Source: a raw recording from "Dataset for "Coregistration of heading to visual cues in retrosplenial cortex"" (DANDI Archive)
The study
Awake mice are head-fixed under a two-photon microscope in a round, air-floated chamber with visual cues on its wall. Heading relative to the wall is changed by a motor, by the mouse's paws, or by turning the mouse. The authors ask how retrosplenial cortex relates the sense of heading to visual landmarks.

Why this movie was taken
It is one of many recordings, not chosen for what it shows. Male mouse SKKS116 (Slc17a7-Cre; TITL-GCaMP6s) expresses the calcium sensor GCaMP6s in excitatory neurons of retrosplenial cortex; brightening reports calcium rises from firing. A motor turns wall and floor around the mouse (first rotation block; the exact lighting is not given). Heading is steady until about 4.5 s, then changes by about 20 degrees per second; full turns end at 22.7, 41.1 and 58.8 s. Cue positions were not recorded. One fluorescence panel, 1.63 µm per pixel, about 780 µm wide. The clip covers 0 to 59.6 s, 150 frames about 0.4 s apart, each averaging 4 raw frames (10 frames/s as in the paper; the file says about 20). It is the first 600 of 5100 raw frames. Sideways motion is corrected; focus shifts remain, and bleaching is uncorrected. Contrast is fixed; the picture may be rotated or mirrored.

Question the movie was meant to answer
Does activity of retrosplenial neurons vary with the mouse's heading relative to the chamber, and if so, how?

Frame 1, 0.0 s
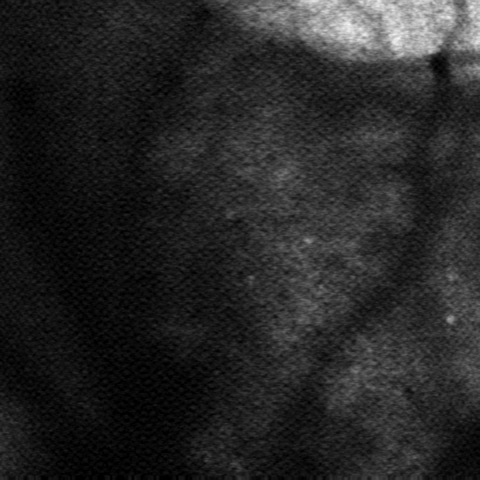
Excitatory neurons of retrosplenial cortex, the population carrying GCaMP6s here, receive visual input and head-direction signals from the anterior thalamus. In other work, some retrosplenial cells fire over a limited range of headings, and landmarks help keep that internal compass aligned with the world. When such a cell fires, calcium enters and the sensor brightens within a few hundred milliseconds, then fades over a second or more, so a burst outlasts the spikes that caused it. The motor is about to turn the wall and floor around the fixed head. The mouse's own head does not rotate, so its vestibular organs should report no turn, and any heading-locked activity must draw on the wall cues or other signals from the moving chamber.

For now heading is steady and the visible population is quiet or only weakly active. Most of the tissue shows a dim, diffuse glow, probably mixed neuropil and out-of-focus cells, with only a few small compact spots that may be somata or processes. Blood vessels, which carry no sensor, probably cast the dark branching bands. The intensely bright, sharply bounded tissue at one edge, crossed by thin vessels, is more likely densely labelled or less shadowed neuropil than concerted firing; one frame cannot tell.

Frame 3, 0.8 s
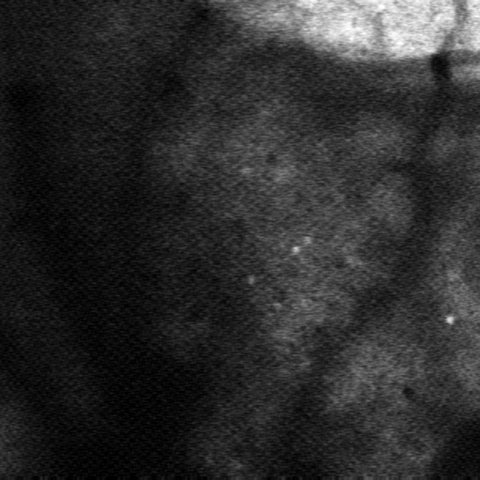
A few scattered excitatory neurons probably begin to fire while the chamber is still at rest. One spot in the middle of the field, absent at the start, is faint by 0.4 s and distinct by 0.8 s, while its close neighbour hardly changes. Another, across the large vessel, brightens over both steps. That climb fits GCaMP6s summing calcium over several spikes, and the spots are roughly 10-13 µm across, about the size of a soma, so they are more likely cell bodies than thin processes.

Since heading is not changing, rotation cannot be driving these cells. They may be firing spontaneously, with arousal or body movement, or because they prefer the present heading; one heading cannot separate these. The diffuse glow and the brightly labelled edge brighten too, by about a sixth, so neuropil activity or a small focal shift may be adding to the rise. The sensor-free round profile, probably a vessel in cross-section, gains no clear contrast, and a spot that brightens several-fold beside an unchanged neighbour favours firing.

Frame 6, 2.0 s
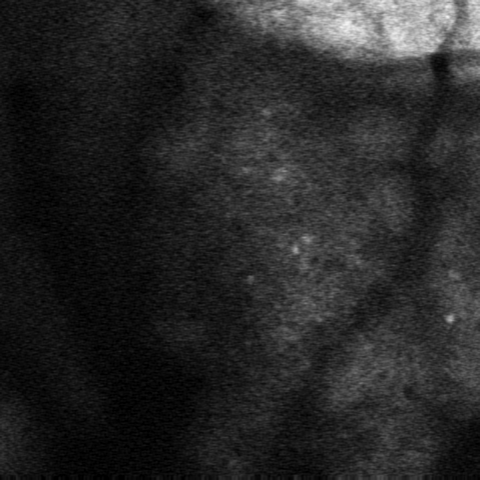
The few active neurons ease off together, and the whole field dims with them. The mid-field cell that had lit up loses about a quarter of its brightness, mostly by 1.2 s, and so does the cell across the large vessel; the diffuse glow falls by about an eighth over the same second. The close neighbour of the mid-field cell stays about as bright, so the two now look more alike. Calcium clearance after a short burst could explain part of this, but GCaMP6s should have dropped further if firing had stopped, and the mid-field cell settles well above its starting level. Meanwhile a small group nearer the bright edge becomes more compact, and a faint spot beyond it appears at 2.0 s, possibly another cell starting to fire.

A slight change of focal plane could dim cells and glow together and reveal other cells. Heading is still steady, so even real firing here would be baseline variation against which later rotation must be judged.

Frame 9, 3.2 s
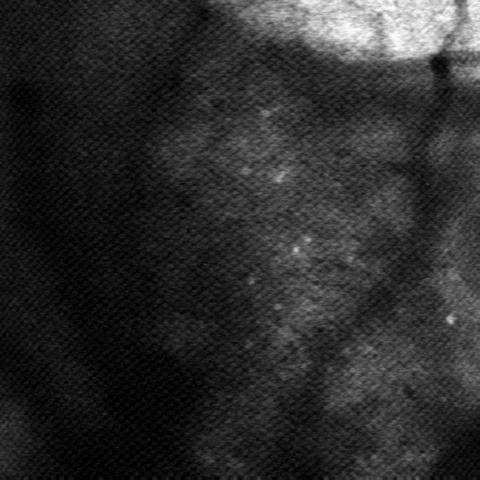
The excitatory neurons show no clear change in population activity while heading stays steady. The same few spots remain visible: the mid-field pair, the small group nearer the bright edge and the bright spot across the large vessel. A single brief burst should have largely faded over this second or so, so these cells are either firing repeatedly or simply hold more sensor or resting calcium than their neighbours; the second needs no activity at all.

One of the mid-field pair becomes sharper and brighter at 3.2 s, and a faint spot appears between the pair and the large vessel's lower course. Several separate spots weaken at 2.4-2.8 s and return together at 3.2 s, as the bright edge also brightens, which suits a focal shift better than coordinated firing. The spot beyond the small group, which I suggested was starting to fire at 2.0 s, also fades and returns, so that reading is now weaker.

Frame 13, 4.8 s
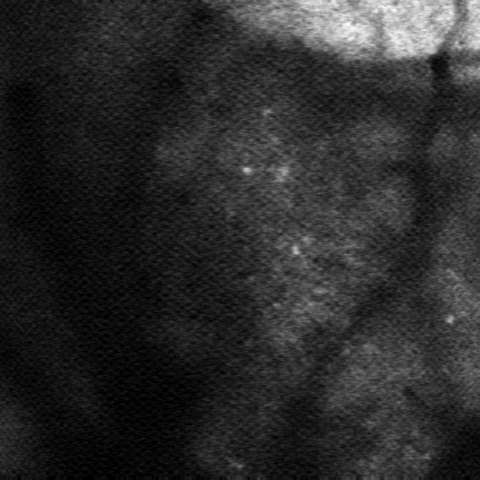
A few excitatory neurons near the bright edge probably fire just before the chamber begins to turn. A soma-sized spot beside the small group is barely visible at 3.2 s, clearer by 3.6 s, brightest at 4.4 s and only slightly dimmer at 4.8 s. A fainter cell toward the edge appears at 3.6 s and stays, and one member of the small group joins at 4.4 s. The glow around them does not rise with them, so calcium building up over several spikes explains this better than a general brightening, although focus still drifts and could favour this one patch.

The rise starts almost a second before heading changes at about 4.5 s, so rotation cannot have started it; spontaneous firing, arousal or preference for the starting heading all remain possible. Elsewhere, the cell across the large vessel weakens slightly. The population shows no general brightening at motion onset, but heading has changed by only about 6 degrees and GCaMP6s responds slowly, so this says little yet about heading tuning.

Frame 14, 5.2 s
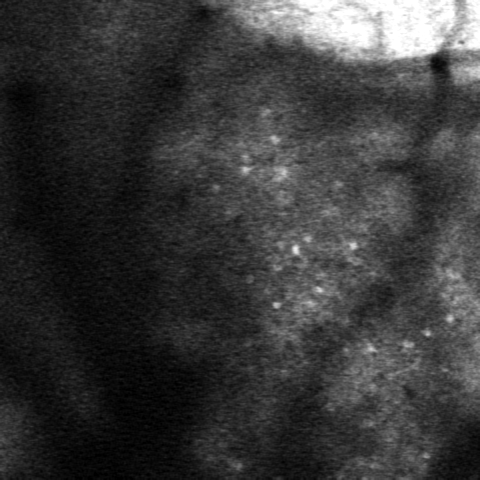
Retrosplenial excitatory neurons respond together to the start of rotation, about 0.7 s after heading began to change. Around the mid-field pair, near the small group and across the large vessel, soma-sized spots appear or sharpen within 0.4 s, roughly doubling the number in view, and the diffuse glow and bright edge rise by about a third. That speed suits GCaMP6s after a burst of spikes, with neuropil calcium rising alongside. Moving wall cues are one plausible drive: in other work, visual motion around a still mouse changes retrosplenial firing, though less than real rotation does (PMC8823706). An arousal response to the motor or the mouse's own paw movements could also drive it.

The brain also seems to shift sideways by a micrometre or two in the same step, so a change of focal plane may contribute. Yet the round vessel-like profile does not sharpen, the neuron that rose before rotation dims slightly, and the bright cell across the large vessel hardly changes, so neither focus nor a uniform brightening explains it all. Heading has moved only about 14 degrees, so this is an onset response more than heading tuning.

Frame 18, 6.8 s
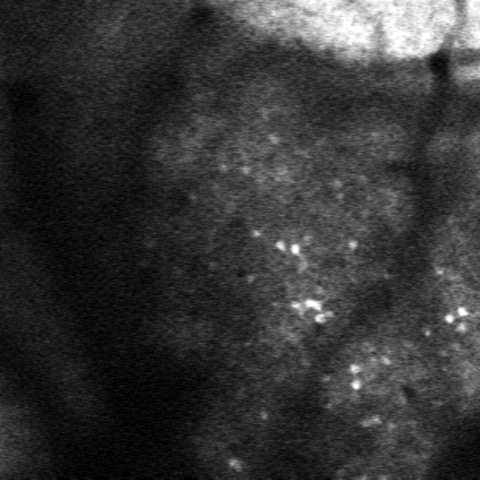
The population response to rotation onset continues and recruits more excitatory neurons as heading moves from about 14 to 46 degrees. Between the mid-field pair and the large vessel, a tight cluster rises sharply by 5.6 s, and adjoining cells join by 6.0-6.4 s. Beside the bright cell across that vessel, one neighbour lights up by 5.6 s and another follows. Farther along that side, one cell brightens by 6.0 s and its partner only at 6.4 s. Most remain bright at 6.8 s, as expected if repeated spikes keep GCaMP6s loaded with calcium.

The diffuse glow stays about a quarter above its resting level, so neuropil activity is sustained and the brightening at 5.2 s was not a brief flash. Not every cell joins: the small group near the bright edge fades, and the neuron that rose before rotation keeps dimming. A lasting change of focal plane might hold some cells in view, but it would not easily produce onsets spread over more than a second. Those staggered onsets could reflect heading preference, passing cues or simply different rise times after one common drive; recurrence at about 23-25 s, when these headings return, would favour a link to heading or cues.

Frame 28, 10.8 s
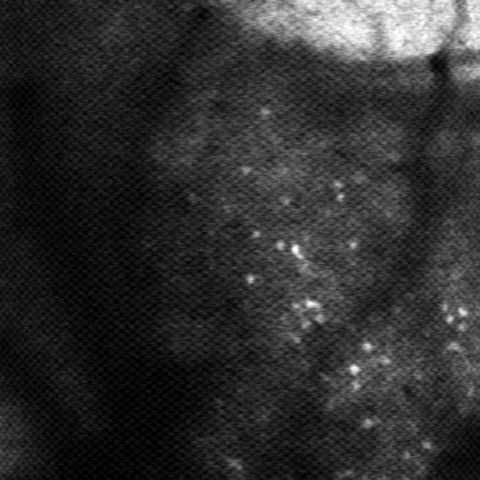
The population response peaks and then subsides as heading moves from about 46 to 126 degrees, and different excitatory neurons peak at different moments within it. The number of distinct bright cells nearly doubles by 8.0 s and is back near its 6.8 s level by 10.8 s, while the diffuse glow falls by about a sixth. Across the large vessel, a soma-sized cell emerges at 7.6-8.0 s, is strong by 8.8 s, then slowly fades; another, above the mid-field pair, follows nearly the same course. A cell below the pair brightens only from 9.6 s and is clearest at 10.8 s, while part of the tight cluster recruited earlier dims.

Deeper on the vessel's far side, one cell fades steadily from about 8.8 s as its close neighbour, which flickers, is strong again at 10.4-10.8 s. Such opposite changes side by side suit separate firing better than a focal shift.

A shared rise and fall lasting several seconds fits an adapting response to motion or arousal; the staggered peaks within it would also fit heading or cue preference, but on this first turn heading and elapsed time advance together. Several cells stay bright throughout, so they show little selectivity over this range. Recurrence near 25-29 s would test the link.

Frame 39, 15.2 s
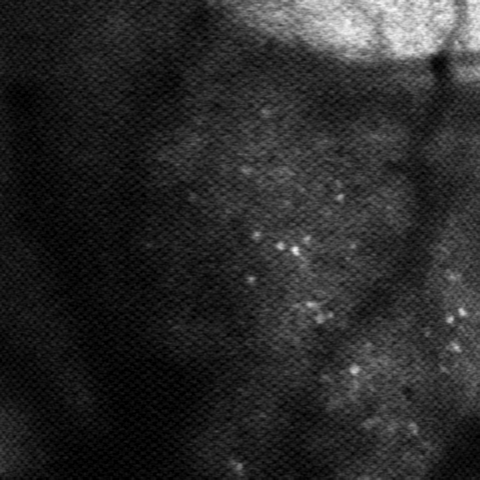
As heading moves from about 126 to 214 degrees, the population response winds down and the active set of excitatory neurons thins out. The diffuse glow returns to about its resting level by 13-14 s, and roughly a quarter of the bright cells are lost. Across the large vessel, a bright cell outlasts its neighbour, which has nearly vanished by 15.2 s. Most of the tight cluster fades, but a small new spot appears at its edge. In the mid-field pair, the stronger cell stays within about a tenth of its peak throughout and its partner fluctuates around a lower level, so calcium stays high in both even as others fall quiet. Slow fading in the rest suits reduced firing as calcium is cleared, and the steady pair argues against uniform dimming.

Around 12.8 s, however, one lone cell dims sharply within 0.4 s, rather fast for GCaMP6s, as the bright cell across the vessel recovers from a brief dip. A focal shift could explain that step, so dips lasting one step are poor evidence of firing. Heading preference, passing cues and declining arousal remain possible; the same headings return near 29-33 s.

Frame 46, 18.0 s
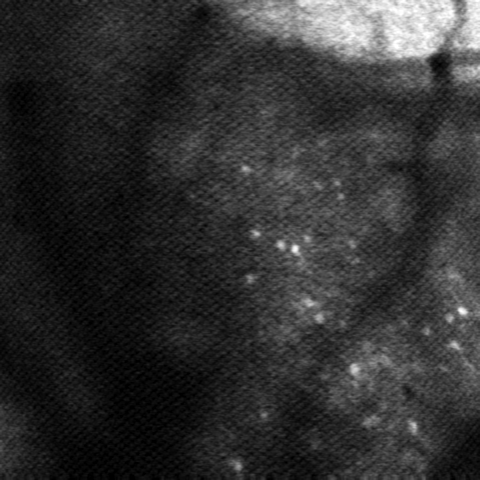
As heading moves from about 214 to 270 degrees, most visible retrosplenial excitatory neurons hold steady while a few probably change their firing. Just beyond the mid-field pair, a cell climbs from 16.4 s to a peak at 17.2-17.6 s and then eases, a pace that suits calcium building up over several spikes. In a close pair across the large vessel, one member loses about a quarter of its brightness while the other stays strong. The brightest mid-field cell also persists, showing little selectivity over these headings. Near the bright edge, the small group visible at rest remains indistinct; the clear spot on that side is the cell beside it that began to rise before rotation and has stayed bright since.

Another bright cell across the vessel nearly disappears at 15.6 s and returns at 16.0 s, too abrupt for calcium clearance and GCaMP6s decay, so focus is probably jumping. That makes single-step changes poor evidence, but trends sustained over several steps still fit changed firing. Heading or cue preference remains untested until about 33-36 s.

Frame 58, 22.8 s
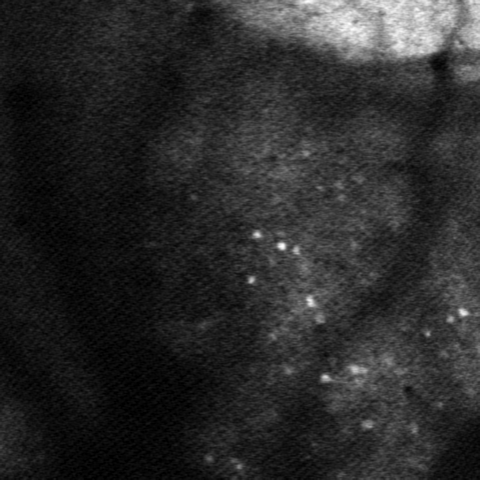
As heading moves from about 270 degrees back to its starting value, retrosplenial excitatory neurons probably continue to fire in overlapping turns. In the mid-field pair, one cell brightens by 18.8 s and stays strong while its partner weakens, and one cell of the tight cluster brightens by 19.6 s and persists. Across the large vessel, a cell fades as its close neighbour emerges at 18.8 s. That neighbour fades after 21.2 s, while a faint cell nearer the vessel becomes strong by 22.0 s. Such handovers would fit successive heading or cue preferences.

Focus again complicates this: several spots around the pair and beyond the vessel appear by 20.4 s and have mostly gone by 22.0 s, and the vessel-like round profile is indistinct meanwhile. The original heading has now returned, yet more cells are bright than at rest and the small group is faint. Heading alone therefore does not fix the population state; ongoing motion, arousal or focus may also contribute. Matching headings on the second turn should be more informative.

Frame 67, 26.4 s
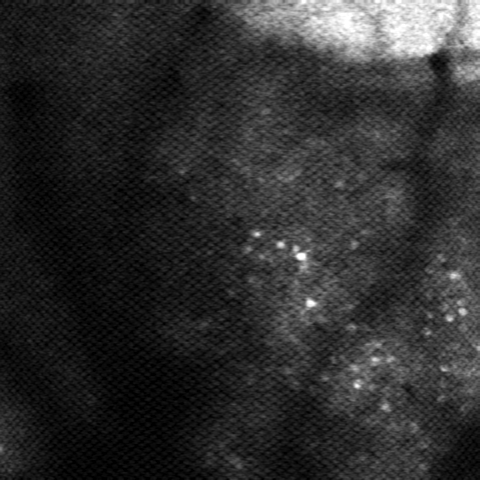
Retrosplenial excitatory neurons probably hand activity on again as heading moves from about 0 to 73 degrees on the second turn. Beside the mid-field pair, one cell is barely visible at 24.8 s and bright by 25.2 s, where it stays, while its nearest pair member weakens. Across the large vessel, the cell that was strong by 22.0 s fades gradually as deeper-lying neighbours on that side emerge from 25.2 s; one of them climbs over five steps to a strong level by 26.0-26.4 s. That slow climb suits calcium accumulating during repeated firing better than a focal shift, whereas the one-step appearance beside the pair could be a sharp burst or a change of plane.

No broad brightening accompanies the passage through the starting heading, so the one at 5.2 s more likely reflected motion onset, arousal or focus. Most of the cells recruited at 5.6-6.4 s do not return at 23.8-24.6 s. The deeper cell across the vessel is an exception worth following: the same position was bright at about 40-85 degrees on the first turn and is bright again at about 55-73 degrees. From 26.0 s the brain is also slightly displaced as extra spots appear, so one recurrence does not yet establish heading tuning.

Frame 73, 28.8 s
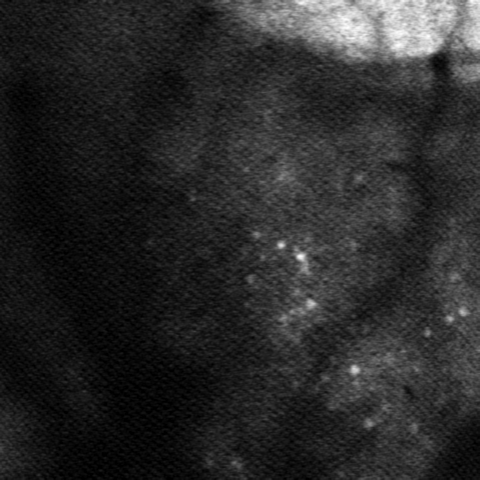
Retrosplenial excitatory neurons probably pass activity between close neighbours again as heading moves from about 73 to 119 degrees. Across the large vessel, one cell fades over 26.4-27.6 s while another, about 25 µm away, is faint at 27.2 s, distinct by 27.6 s and strong from 28.0 s; other members of that group sink into the glow. Farther along that side, a bright cell declines over about two seconds, a pace that fits calcium clearance once firing drops. In mid-field, the two brightest cells dim but persist, while small spots near the lower one appear by 27.2 s and remain.

The vessel-like round profile is sharp again by 28.8 s, so a focal shift may have exchanged some cells and dimmed others. These headings match about 8.2-10.6 s on the first turn, when a cell across the vessel and later one below the pair also brightened. The resemblance is suggestive, but the timing differs by up to a second and I cannot be sure these are the same cells, so heading tuning remains unproven.

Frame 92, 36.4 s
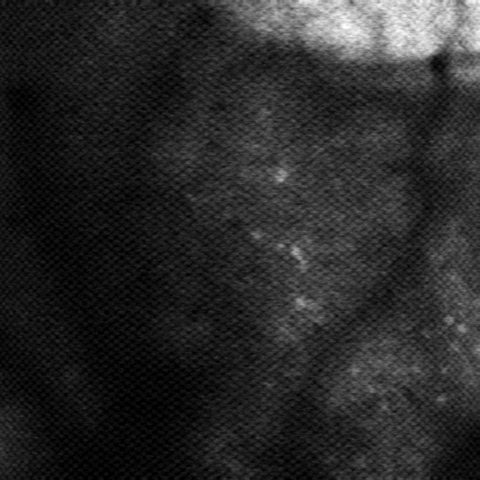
One retrosplenial excitatory neuron near the bright edge probably starts sustained firing as others fall quiet, while heading moves from about 119 to 268 degrees. In the small group there, a diffuse patch becomes a compact bright spot within 0.4 s at 31.6 s, holds for nearly 3 s and then fluctuates but remains visible to 36.4 s. In mid-field, one pair cell fades slowly from 30.0 s and is weak by 33-35 s; the cell just below the pair fades from about 32.4 s. The other pair cell had already dimmed before 29 s and partly returns from 35.6 s. Losses spread over seconds suit calcium clearing after firing drops.

Recurrence with the first turn is poor here. The small group was indistinct over these headings then, whereas it was visible at rest, and the pair cell that is dim now was near its brightest. Heading alone therefore does not set these cells' activity, and a gradual change in drive or focal depth is at least as likely. Focus still interferes: across the large vessel, a bright cell dips at 30.0 s and recovers by 30.4 s, and the vessel-like profile is blurred around 35 s, when many cells are faint. A third turn is needed.

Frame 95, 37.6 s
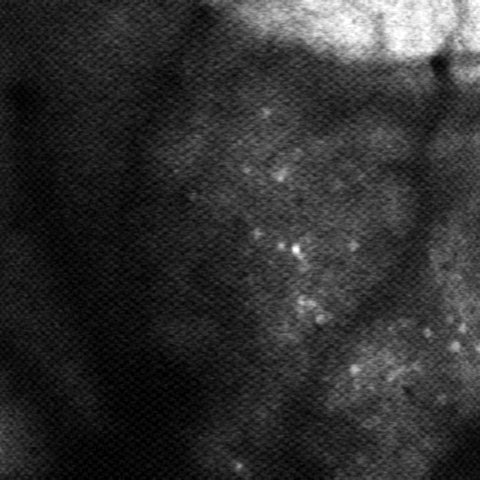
Part of the retrosplenial network probably resumes firing as heading moves from about 268 to 291 degrees. One mid-field pair cell, dim from about 28 s and partly back since 35.6 s, brightens sharply at 37.6 s while its partner climbs more gradually. A cell of the tight cluster appears in the last two steps, as do a few isolated soma-sized spots. The small group near the bright edge stays bright. Across the large vessel, one cell fades while a neighbour roughly 40 µm away strengthens over several steps, the clearest sign of separate calcium changes.

On the first turn, a pair cell brightened near 283 degrees and a cluster cell near 300, but those were the other member of the pair and a different cell of the cluster, while the pair cell rising now was already strong throughout that quarter turn. What recurs is therefore local recruitment, not the same cells, which is weak support for heading or cue preference. The vessel-like profile and bright edge also sharpen by 37.6 s; returning focus could account for much of the sudden brightening, while the slower exchange across the vessel is harder to dismiss.

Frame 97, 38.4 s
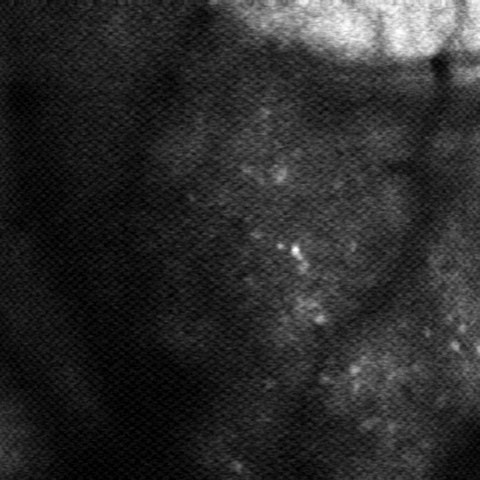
Part of the retrosplenial network probably keeps firing as heading moves from about 291 to 307 degrees, while much of the apparent recruitment at 37.6 s does not last. The bright mid-field pair cell remains strong, and a neighbour just below it becomes more distinct over 38.0-38.4 s, consistent with calcium building up locally. In the tight cluster, the cell nearest the large vessel stays bright while the spots farther from it sink into the glow. Several isolated spots also fade, and the small group near the bright edge becomes more diffuse.

Much of this fading takes only 0.4-0.8 s, fast for GCaMP6s, and the vessel-like profile blurs and the bright edge dims by 38.4 s, so a focal shift probably contributes. The isolated spots and most of the cluster are therefore poor evidence of firing. The sustained pair cell is better evidence, and the same cell was strong over these headings on the first turn, but it was strong over most of that turn, so it shows little preference.

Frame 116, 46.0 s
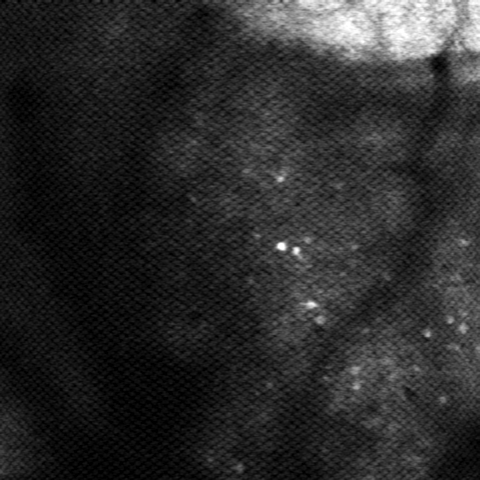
A retrosplenial excitatory neuron probably starts sustained firing as the third turn begins, while heading moves from about 307 to 100 degrees. The fainter member of the mid-field pair stays dim through 42.4 s, rises over 42.8-43.2 s (about 35-43 degrees) and remains very bright, while its partner, already bright, hardly changes. A tight-cluster cell strengthens from 43.2 s as its neighbour nearest the vessel fades. Near the bright edge, one cell of the small group stays bright as the rest of the group fades.

Across the large vessel, a cell bordering it is bright at 40.8-42.0 s but faint by 42.4 s, as a close pair deeper on that side brightens by 43.2 s, one of them staying strong to 45.6 s.

Two of these events match earlier turns at the same positions. The vessel-side cell was bright as the first turn ended, and the deeper cell across the vessel peaked at about 45-90 degrees on all three turns. These are the best candidates so far for heading or cue preference. The pair does not repeat: on the second turn this cell was already bright, and the small group, dim at these headings before, now stays bright. The brain is also slightly displaced at 44.4-45.6 s, as it was near these headings on the second turn, so movement locked to rotation could help the repeat.

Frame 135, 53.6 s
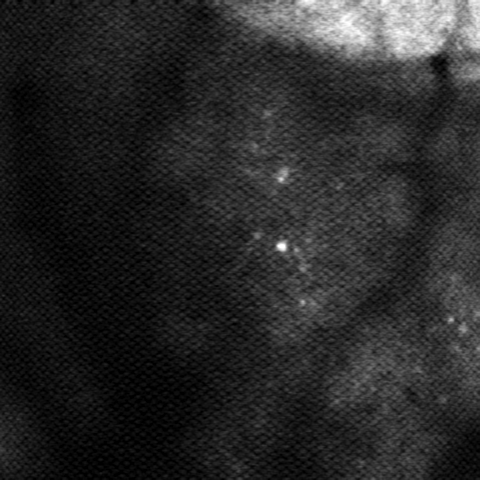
Retrosplenial activity thins as the third turn moves from about 100 to 254 degrees, leaving a few excitatory neurons that probably keep firing. One cell of the small group near the bright edge, bright ever since 31.6 s, stays so throughout; a neighbour lights up within 0.4 s at 51.2 s (about 205 degrees), making the group an elongated patch, and then fades slowly to 53.6 s, as calcium clears after a burst. The persistent cell has now been bright for more than a full turn, including headings at which it was dim before, so its activity is not set by heading. Its neighbour's burst has no clear match on the first turn and only a weaker one on the second.

The mid-field pair agrees only partly with earlier turns. One member dims over 46.4-50 s, somewhat later in the turn than it dimmed on the second; the other stays bright to 254 degrees, whereas both had faded by these headings then. Firing in this pair probably depends on something besides heading, such as arousal or slow changes in excitability. The tight cluster and several cells across the large vessel fade over seconds, as reduced firing would allow. A slow drift in depth may contribute, though it would have to spare the two cells that stay bright.

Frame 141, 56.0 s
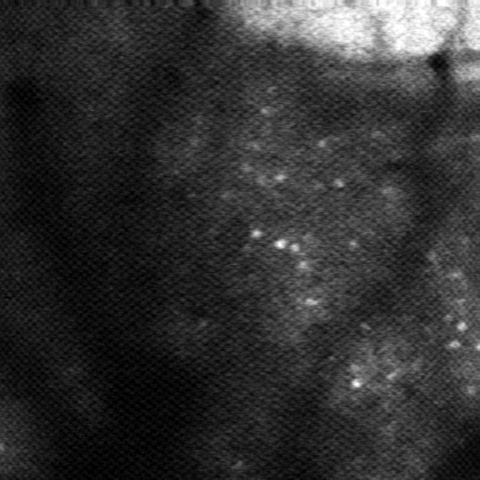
Retrosplenial excitatory neurons probably resume firing in part as heading moves from about 254 to 303 degrees, but brain movement makes the recruitment look larger. The clearest case is a cell on the far side of the bright mid-field cell from its pair partner: it brightens unevenly from 54.4 s and is strong by 55.6-56.0 s, as calcium building up over several spikes could produce. The pair partner itself stays dim and only begins to brighten at 56.0 s. In the small group near the bright edge, the neighbour that lit up near 205 degrees fades by 55.6 s, leaving the persistent cell.

From 55.6 s, many isolated spots appear within 0.4-0.8 s, joined at 56.0 s by the tight cluster and a strong cell across the large vessel. The bright pair cell dips at 55.6 s as they appear, the bright edge brightens, and the brain shifts sideways by several micrometres in that step, so tissue probably moved through the focal plane.

Similar broad recruitment came near 315 degrees on the first turn and 291 on the second, and the first also came with sideways displacement. That recurrence could mean heading or cue preference, but rotation might displace the brain at the same phase each turn, so recurrence alone cannot exclude a focal artefact.

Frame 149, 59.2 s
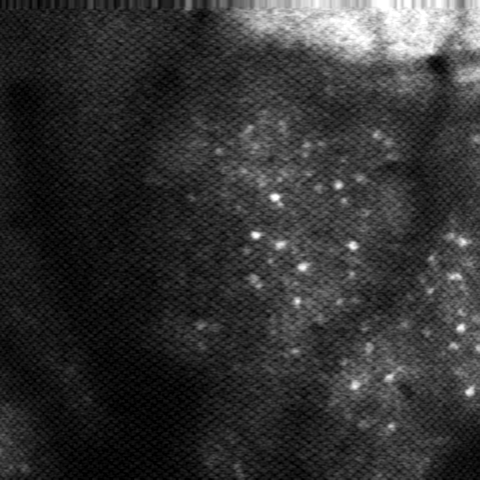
Retrosplenial excitatory neurons are probably handing activity on as heading passes from about 304 degrees to the start of a fourth turn, while brain movement changes which cells are in view. Both mid-field pair cells are strong at 56.4 s; one falls by half by 57.6 s and is nearly gone by 58.0 s, and the other dims, as the neighbour just below them climbs over three steps to become bright. A cell between the pair and the large vessel strengthens from 58.0 to 59.2 s, a pace suiting calcium accumulation during repeated firing.

Other swaps look focal: lower in mid-field, one spot is replaced by another about 20 µm away by 57.6 s, and many small spots sharpen together by 59.2 s. The sideways correction also grows after 57.2 s, so the brain moved by up to several micrometres.

The neighbour's rise near 328 degrees resembles the first turn, when the same position was bright at about 298-330 degrees, better than the second, when it rose only weakly. On both strong occasions, though, the brain was displaced the same way, so a cell carried into focus would look the same. Across three turns, heading-related activity is plausible, but cues, rotation-locked movement and focus remain unseparated.

